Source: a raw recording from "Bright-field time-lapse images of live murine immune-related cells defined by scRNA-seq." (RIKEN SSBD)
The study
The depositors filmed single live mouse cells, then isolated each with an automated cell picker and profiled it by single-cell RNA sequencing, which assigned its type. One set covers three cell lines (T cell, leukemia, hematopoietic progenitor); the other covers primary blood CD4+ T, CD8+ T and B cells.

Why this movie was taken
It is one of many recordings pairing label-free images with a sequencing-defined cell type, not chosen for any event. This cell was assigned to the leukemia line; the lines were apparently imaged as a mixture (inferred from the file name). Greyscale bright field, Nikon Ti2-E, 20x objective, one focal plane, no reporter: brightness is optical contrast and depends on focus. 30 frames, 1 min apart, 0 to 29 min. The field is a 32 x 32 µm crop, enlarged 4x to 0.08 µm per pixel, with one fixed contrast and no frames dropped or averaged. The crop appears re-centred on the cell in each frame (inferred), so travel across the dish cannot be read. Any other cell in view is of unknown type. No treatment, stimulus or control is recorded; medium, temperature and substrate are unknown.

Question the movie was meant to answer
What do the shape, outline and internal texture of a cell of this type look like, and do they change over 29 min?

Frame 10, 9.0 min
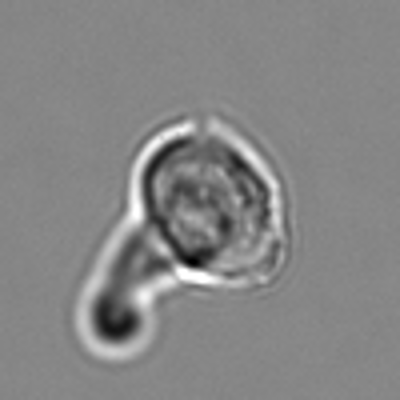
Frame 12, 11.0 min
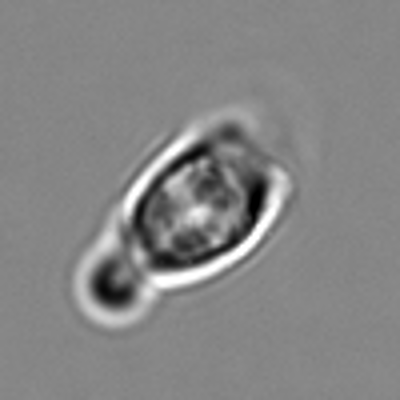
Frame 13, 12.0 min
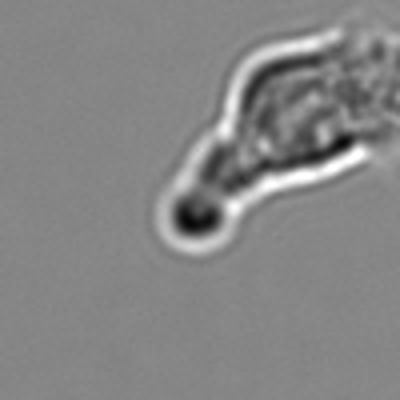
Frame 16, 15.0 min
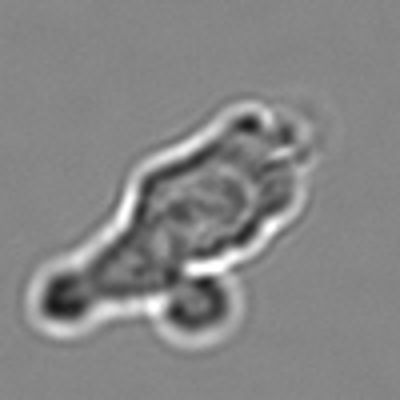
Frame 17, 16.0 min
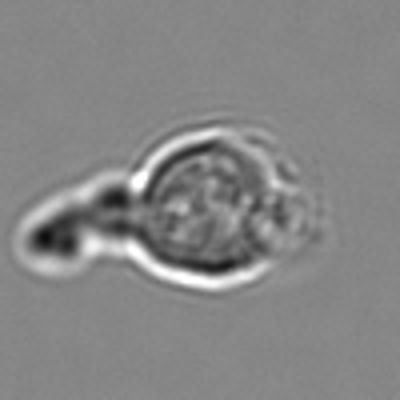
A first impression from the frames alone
New fronts sit mostly on one side of the axis, ahead of the turn, and the rear follows. From about 8 min the front is usually not exactly opposite the tail but displaced clockwise of that point, clearly at 9-10, 13, 17, 20-23 and 26-28 min; at 11, 12, 14-16 and 19 min it is close to opposite or slightly the other way. After large displacements the tail often swings the same way: after 20 min, and from 27 to 28 min. This order suggests that protrusion steers and the rear catches up, rather than the cell spinning as a rigid body. It could explain the net turn: each front restarts preferentially on the same flank of the old one. Inference only: residual activity beside the fading front, or a local inhibitor left on the other flank, could bias the next site.

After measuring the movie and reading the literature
Cell's front points into its turn
In one crawling mouse leukemia cell the active front sat mostly to the clockwise side while the tail swung clockwise (18 of 22 frames), but the images cannot show that the front steers the tail or that fronts restart on a preferred flank.

The tests that would decide this cannot be run here: no travel across the dish, no sampling faster than 1 min, no front marker, no second turning cell. The time-order tests that could be run did not support the claim.

A crawling white blood cell has an active front and a narrow tail. The first reader proposed that new fronts arise on the clockwise flank and that the tail catches up.

What is seen, in 1 of 1 turning cell: from 8 to 29 min the front lay clockwise of the point opposite the tail in 18 of 22 frames, by 38 degrees on average by hand and 21 degrees from the outline. Using the tail's neck gives 18 of 22 again; halo loss gives 15 of 22. The tail swung about 308 degrees clockwise. Allowing for neighbouring frames being alike, p is 0.016-0.033 in 3-min blocks and 0.06-0.12 in 5-min blocks. Hand marking was not blind and the window was picked from the same data; over the whole movie the outline measure no longer excludes zero.

Between 0 and 6 min the tail swung the other way, and at 1-6 min the mean offset is negative by every measure. This suggests that the front points into the turn under way and is not tied to one flank, but it rests on six frames and one uncertain tail step.

What is not shown is order. Within 8-29 min the offset predicts neither the next nor the previous tail step (p>=0.15). Over the whole movie the correlation with the next step, 0.43, equals a jitter null of 0.41, and the lead-lag asymmetry gives p=0.10. Successive front steps kept direction in 9 of 20 cases, so same-flank restart has no support.

The other tailed leukemia cells do not help: 0 of 2 turn. One, plate15_41, holds its front counter-clockwise in 20-21 of 30 frames without turning that way, so a side-biased front does not always turn the tail.

My preferred reading, at 55%, is an ordinary dragged tail behind a wandering front. Simulations without side preference reproduce this cell's correlations, and 8-28% of runs are as one-sided. Parameters were chosen, not fitted. Rotation with independent front scatter, and rear-led turning, remain open.

The record reports none of this and no paper was found. The nearest work opened, PMC10553818, shows lateral front activity steering HL-60 cells; only a single-cell description is new. Uncropped imaging every 5-10 s of many turning cells would decide.

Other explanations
1. Fronts restart on the same flank (local memory or inhibitor), the first reader's mechanism. For: 18/22 on one side. Against: successive front steps same sign 9/20, chance; mean offset negative at 1-6 min. Fronts formed between frames are missed. About 10%.
2. Front and tail turning together as one body, with independent front scatter. For: lag-0 slope of front on tail steps 1.09, r=0.52; simulated independent rotation covers the asymmetry and manual r next. Against: offset spans -74 to +112 deg, so strict rigid spinning is excluded; observed r previous 0.52 (manual) and 0.27 (automatic) lie above its range [-0.51 to 0.22]. About 12%.
3. Rear-led turning. For: offset correlates as well with the previous tail step (manual 0.52); a model exists in which asymmetric rear myosin locks rotation (PMC5705165). Against: asymmetry favours the front, only p=0.10. About 13%.
4. Measurement coupling: the tail angle enters both offset and next tail step. Jitter null 0.41 against observed 0.43; non-turning cells 0.27 and 0.34. It can explain the stepwise 'rear follows' evidence entirely, but not the mean offset.
5. One-sided external cue. No neighbour visible; untestable. About 10%.

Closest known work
Nearest opened: PMC10553818 (passages). Neutrophil-like HL-60 cells turn continuously, rather than depolarise, when one lateral edge is kept stimulated; local negative feedback on Rac acts at the front. Same: lateral front activity accompanies continuous turning of a polarised leukocyte-like cell. Differs: imposed optogenetic stimulus, many cells, biosensors; here one unstimulated cell (no stimulus recorded), bright field, no causal test. Left as new: only the description of one mouse leukemia cell.
PMC8595366 (opened): polarised neutrophils often steer the original front through a U-turn; the rear is refractory. Differs: HL-60 in channels.
PMC2668753 (opened): Dictyostelium split pseudopods alternate left/right about 3:1. Differs: the finding claims same-side repetition, which I do not find.
PMC7465517 (opened): pseudopod memory and order, said to extend to neutrophils.
PMC5705165 (opened): model of rotation locked by asymmetric rear myosin.
PMC9225946 (opened): zebrafish neutrophils, front actin enrichment correlates with turning after wounding.
PMC3310873, PMC7877599, PMC10150694: not opened, abstracts only.

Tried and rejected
Farthest contour point as front: latched onto second lobes and shoulders at 4, 21 and 28 min. Offset vs next tail step as a lead test: the jitter null reproduces it. My earlier statement that the two non-turning cells lack side bias: withdrawn, plate15_41 has one. A single 5-min block correlation of 0.8: replaced by a range, because it depends on block size and leans on the early frames.
Artefacts: frames are single exposures, none dropped or averaged (record), with no duplicates. Cropping shifts but does not rotate the image, so angles are usable; it cuts the outline at 12, 13, 14 and 26 min (also 3, 5, 6, 8 min) and removes travel. Sign survives exclusion of those frames (14/17). One focal plane makes a lobe outside focus (27 min) ambiguous. Selecting the 8-29 min window inflates the bias: whole-movie mean is +23 manual (CI 3-42), +10 automatic (CI -3 to 23). Dropping 0-1 and 27-29 min steps: r next 0.38, previous 0.47.

